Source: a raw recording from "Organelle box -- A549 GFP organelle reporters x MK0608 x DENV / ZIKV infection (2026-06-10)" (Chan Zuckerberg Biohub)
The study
Live human A549 lung adenocarcinoma cells carrying one GFP organelle marker and one mCherry virus reporter are imaged every 6 h on a spinning-disk confocal, with or without dengue or Zika virus, and with MK-0608 (which blocks viral genome replication) or its solvent DMSO.

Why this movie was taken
It is one of 9 fields of well 09, uninfected cells with 30 µM MK-0608, a drug control without virus; companion movies show uninfected DMSO and dengue-infected wells. Nobody chose it for what it shows. Top left: GFP-TOMM20 (mitochondrial outer membrane), maximum projection that may not span the cells' whole depth. Top right: label-free phase, one plane. Bottom left: mCherry pAL40, a dengue infection sensor; from general knowledge, such sensors are anchored in the endoplasmic reticulum and move into the nucleus when cut by viral protease. Bottom right: merge, GFP green, mCherry magenta. Only 4 frames: 0, 6, 12 and 18 h after the first; cells can move, divide or detach unseen between them. 0.352 µm per pixel. Fluorescence is reduced in size, gamma 0.7, fixed contrast; bright parts can saturate. Bleaching, drift and focus are uncorrected.

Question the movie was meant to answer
Without virus but with the drug, what do the mitochondria, the sensor signal and the cells look like over 18 h, and does anything change?

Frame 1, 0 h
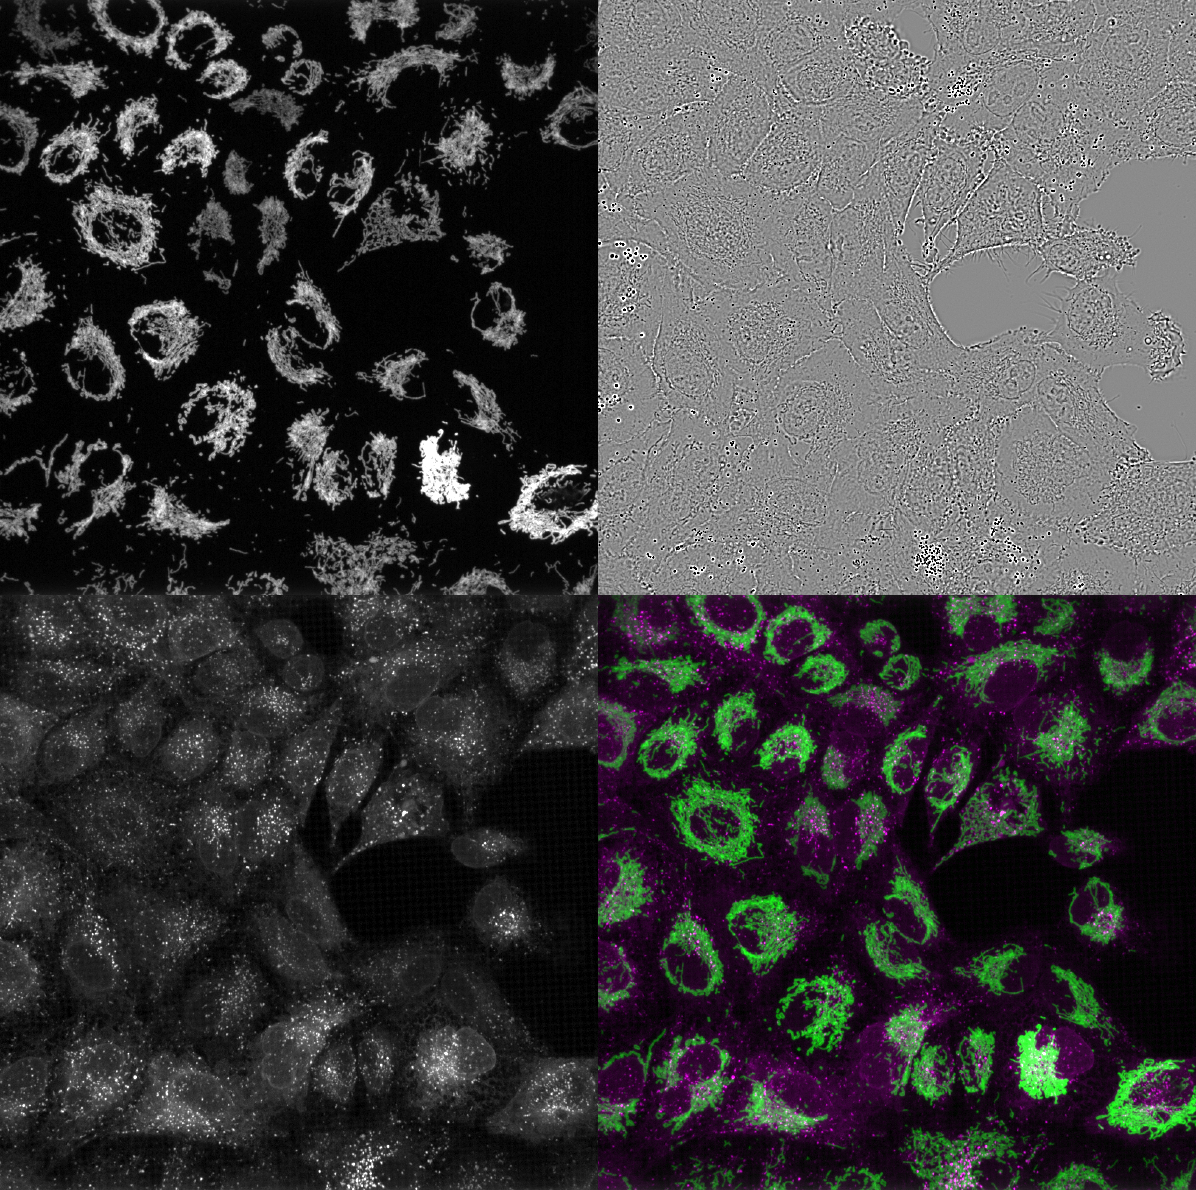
These A549 cells form an epithelial sheet in which mitochondria, marked by GFP-TOMM20 on their outer membrane, are shaped by fusion, fission and transport along microtubules. The dengue sensor should stay outside the nucleus unless viral protease cuts it, as in a related ER-anchored reporter [PMC9640912], so without virus it gives the uncleaved baseline. MK-0608 is a nucleoside analogue that cells must phosphorylate before it can stop a viral polymerase. Related 2'-C-methyl ribonucleotides are also used by mitochondrial RNA polymerase and stop its transcripts in vitro [PMC3499576], so mitochondrial shape is a sensible place to look for drug toxicity, although shape does not measure respiration.

At this point the cells look largely healthy. Most hold dense, tubular mitochondria in rings or crescents around the nucleus. A few hold shorter, thicker pieces, so that form is present from the start, and there is no sheet-wide fragmentation. Two cells near the lower free edge have far stronger TOMM20 signal than the rest, probably from higher expression of the marker. Beside a small hole in the sheet, two small, rounded cells with beaded margins and matching mitochondrial rings are probably daughters of a recent division.

The sensor is diffuse with bright puncta, often clustered near the nucleus; these may be lysosomes holding mCherry, which keeps fluorescing there [PMC3931630], but nothing here identifies them. Most nuclei are not filled above the cytoplasm, though a few are faintly outlined or slightly brighter. The sheet is nearly closed except for gaps on one side, about 3,700 µm² in all, where bordering cells extend fine spikes, either filopodia or retraction fibres.

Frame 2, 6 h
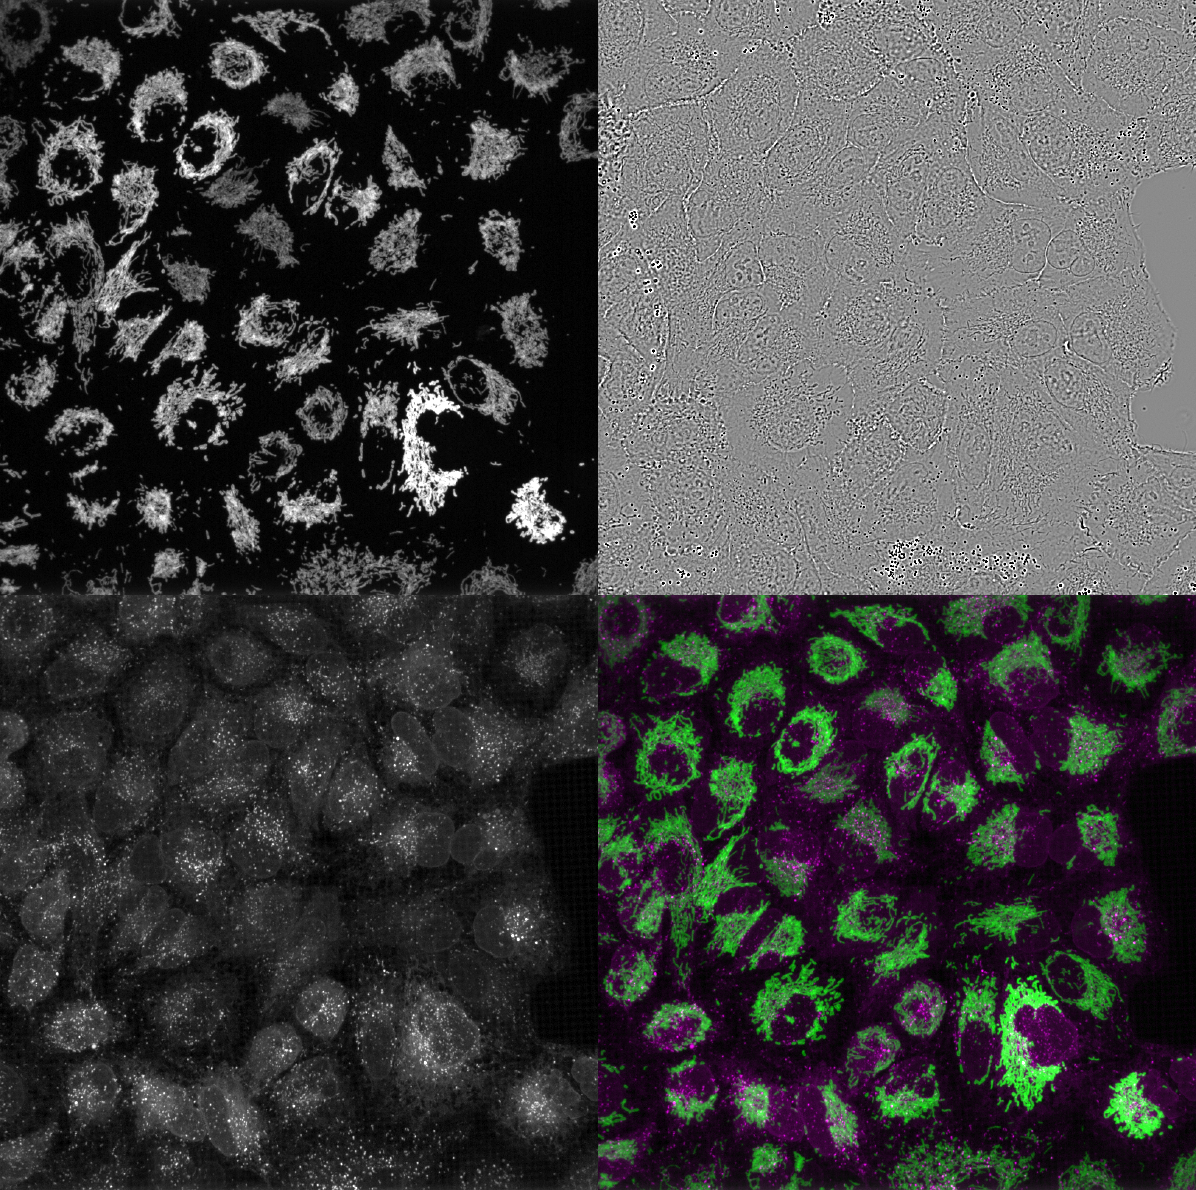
The A549 sheet has moved into open space, so the drug has not stopped the cells from spreading. Cells now cover the inner gap, and only a bay remains at the free edge, where the border is smoother with fewer spikes; open area has fallen from about 3,700 to 1,600 µm². Actin-driven protrusion and crawling by neighbours would do this in six hours; divisions may have helped. Two neighbouring small, rounded cells with similar mitochondrial rings could be daughters, but no mitosis was caught.

Mitochondria remain mostly tubular while rearranging with cell shape. One of the two strong TOMM20 expressers, if it is the same cell, has spread its compact mass into a long crescent beside a large nucleus; the other is now a compact patch. A broad, flat cell holding short, thick mitochondria around what looks like one nucleus is probably one that already had them at 0 h, and no sheet-wide fragmentation or swelling has appeared.

The sensor is still diffuse with puncta. The brightest sensor signal, mostly puncta, is about 14% dimmer while the diffuse signal has not fallen, so uniform bleaching alone does not explain it; turnover, cell movement or focus could. Some nuclei lie at or slightly above cytoplasmic level. Without viral protease, this probably reflects sensor around or leaking into nuclei, making faint nuclear signal a baseline rather than evidence of infection.

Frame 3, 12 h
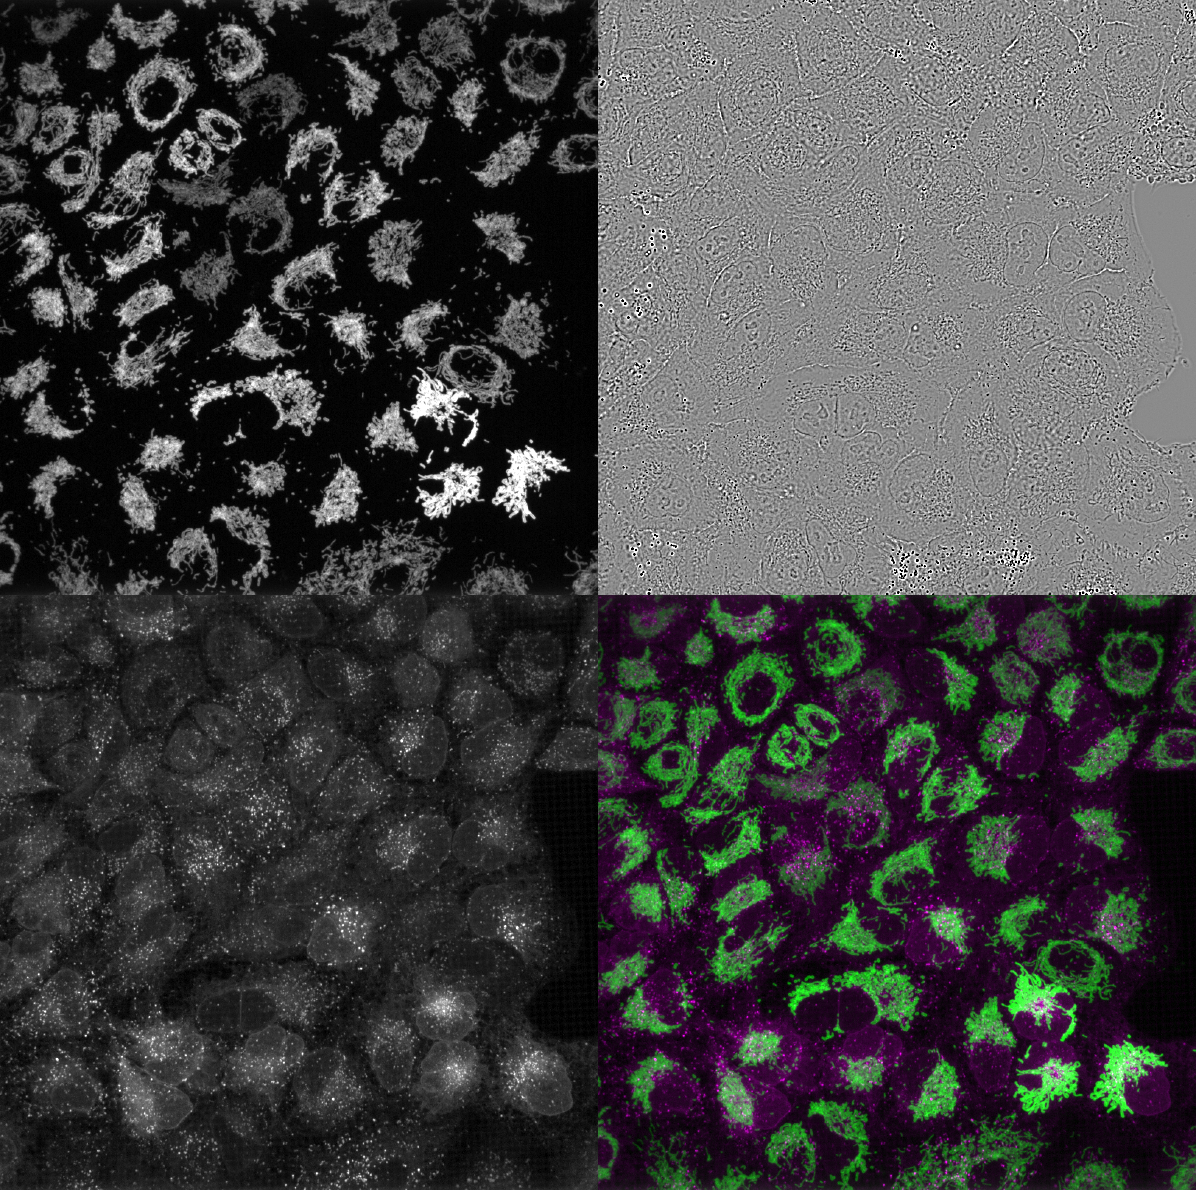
Cells are probably still dividing with the drug present. One of the two strong TOMM20 expressers, a single crescent around one large nucleus at 6 h, has been replaced by two similarly bright neighbours, each with its own sensor cluster, while the other strong expresser persists beside them. The two neighbours together cover about as much strong TOMM20 area as the single cell did, which fits a mother sharing mitochondria and marker between daughters, although mitosis was not caught. A ring-shaped cell higher in the sheet likewise gives way to two small adjoining rings.

Elsewhere, one mitochondrial arch borders two closely paired nuclei separated by a straight line, either a binucleate cell or daughters still pressed together. The short, thick mitochondria match those of a cell close by that seemed to have one nucleus at 6 h, so it probably went through nuclear division in this interval. Their form therefore looks like that cell's earlier state, not a new response. Across the sheet, cells with long tubules and cells with shorter pieces still sit side by side, a mixture also present in uninfected DMSO wells.

The free edge has advanced little, its bay shrinking only about 10%, so the earlier rapid spreading has slowed. Sensor puncta are tightly clustered beside some nuclei, as before, but nuclei remain unfilled, and the paired ones are darker than their cytoplasm, as expected without viral protease.

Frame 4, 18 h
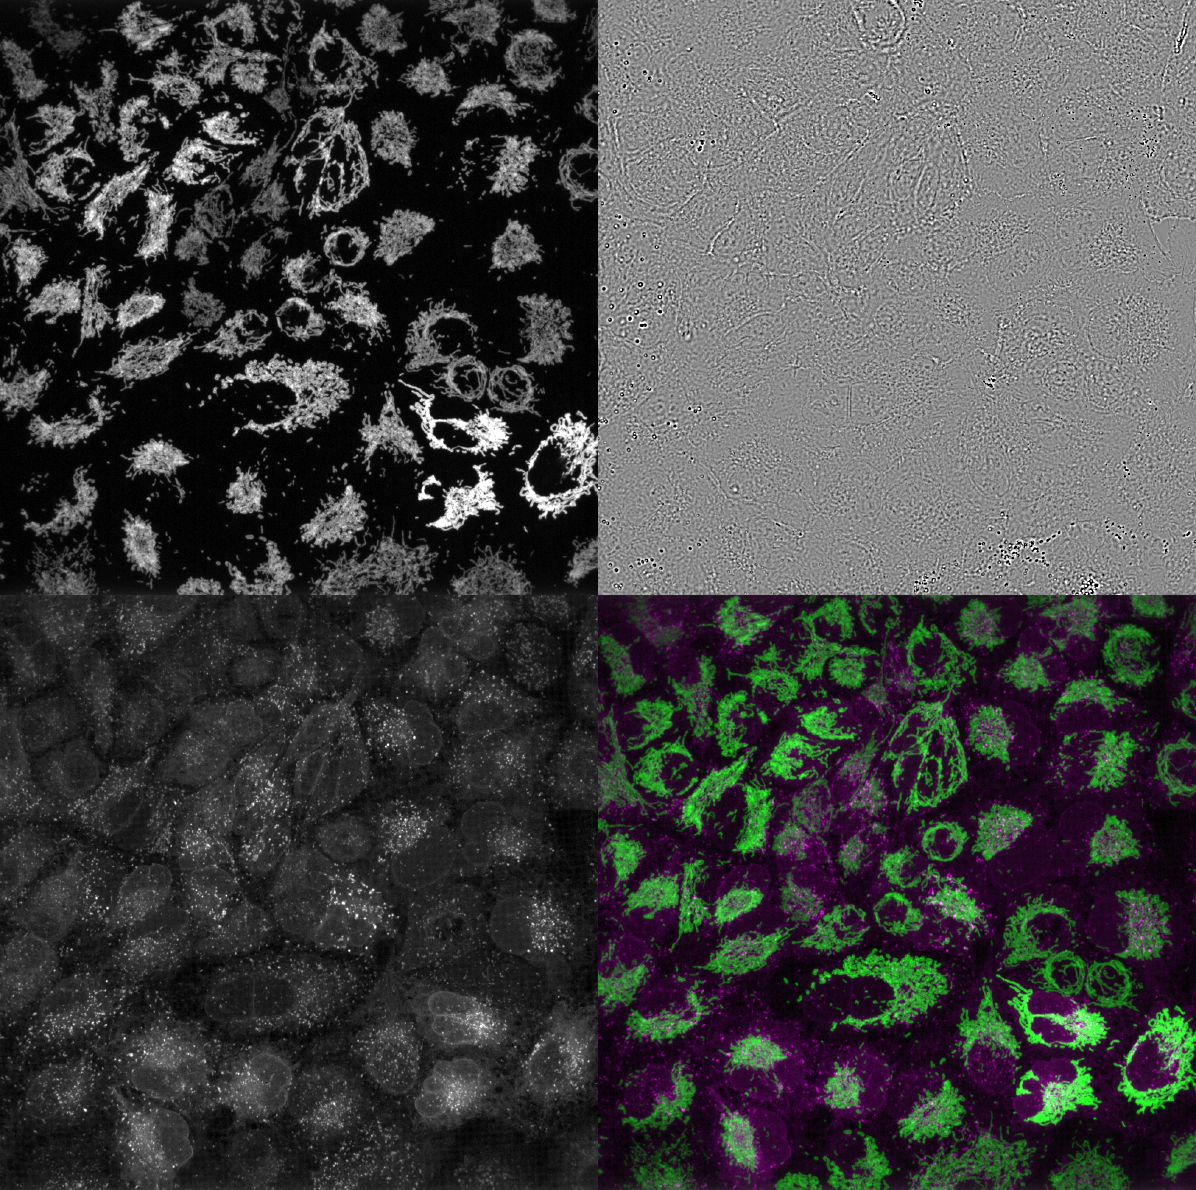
The A549 sheet has all but closed its last bay, leaving only a small notch of roughly 50 µm² at the border of the field, so spreading and probably division continue with MK-0608 present. Beside the former edge, one cell's broad mitochondrial ring has given way to two small adjoining rings, as expected of recent daughters. The earlier ring pair has probably opened into crescents, which fits daughters respreading. All three strong TOMM20 expressers persist.

The paired nuclei still share one mitochondrial crescent and one sensor-marked cell outline, and the straight line between them still spans only the nuclei. That favours a binucleate cell with nuclear envelopes pressed together, perhaps from failed cytokinesis. Its mitochondria remain short and rounded. Higher in the sheet, long, sparse strands run around several dark spaces where two neighbouring cells lay at 12 h, so this may be two cells crowded over each other. With no sheet-wide shift either way, this looks like cell-to-cell variation; uninfected DMSO wells show a similar range, including cells with short mitochondria, although a mild drug effect is not excluded.

Sensor puncta persist. Some nuclei are outlined or faintly raised, but there is no general nuclear filling. In dengue-infected DMSO cells the same sensor fills most nuclei by this time, so its absence here fits the lack of viral protease.

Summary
Mitochondria in these A549 cells follow cell shape and division. The ER-type sensor should stay outside nuclei without viral protease. At 0 h the sheet had gaps of about 3,700 µm², and most cells held tubular mitochondrial rings or crescents. By 6 h the open area was about 1,600 µm², probably closed by crawling; it changed little to 12 h, about 1,400 µm², and only a small notch was left by 18 h.

Division probably continued. A small, rounded pair at 0 h looks recently divided. Two strong TOMM20 expressers at 0 and 6 h became three at 12 and 18 h, which fits one cell dividing between 6 and 12 h. Paired small rings replaced a single ring higher in the sheet by 12 h and another near the former edge by 18 h. No mitosis was caught, and migration into the field remains possible.

Long tubules and short, rounded mitochondria coexisted throughout; the clearest cell with short mitochondria probably had them already at 0 h. The sensor remained diffuse with puncta, without general nuclear filling. The brightest sensor signal, mostly puncta, dimmed by about a fifth over 18 h while the diffuse signal did not fall.

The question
The movie answers this in large part. All four frames show an intact population with mostly network-like mitochondria, and the sheet nearly closes. Sensor puncta persist, and some nuclei are rimmed or slightly raised in every frame, so faint nuclear signal belongs to the baseline: sampled nuclei stayed within about 1.5 times their surroundings except one beside open space, whereas filled nuclei in a dengue-infected DMSO well were about 5 to 30 times brighter than theirs. No gross toxicity is visible. Two uninfected DMSO fields show the same mixture of long and short mitochondria, similar rimmed nuclei and, in one of them, clear gap closure, so nothing here points to a drug effect. A small effect is not excluded: few fields were compared, six-hour gaps hide individual histories, and mitochondrial shape does not measure respiration or mtDNA transcription.

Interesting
1. One large cell holds paired nuclei and a single mitochondrial crescent at 12 and 18 h, and its likely predecessor at 6 h seemed to have one nucleus. Failed cytokinesis is therefore more likely than fusion. I am moderately confident it is binucleate: the straight line between the nuclei could be a cell boundary, but it spans only the nuclei and fits two nuclear envelopes pressed together. A membrane and DNA stain with 10-minute imaging would decide, and counts across DMSO wells would test for a drug link.

2. Long mitochondrial strands at 18 h surround several elongated dark spaces, with faint sensor outlines there. Two neighbouring cells lay at this place at 12 h, so crowded, overlapping cells could explain it; a lobed nucleus, several nuclei or vacuoles could also exclude mitochondria. My confidence in the pattern is high, in its cause low; z-stacks with membrane, DNA and lamin stains would tell.

3. Sensor puncta often gather beside or in the hollow of the nucleus, where mitochondria are also dense, in every frame and in DMSO wells. Lysosomes clustering near the centrosome could explain this, since mCherry stays fluorescent in lysosomes [PMC3931630]. I am fairly sure of the clustering, unsure of the identity. Fine detail in the two signals does not match, even in the strongest TOMM20 expressers, so GFP bleed-through is unlikely to create the puncta. LAMP1 and pericentrin staining and nocodazole would test it.

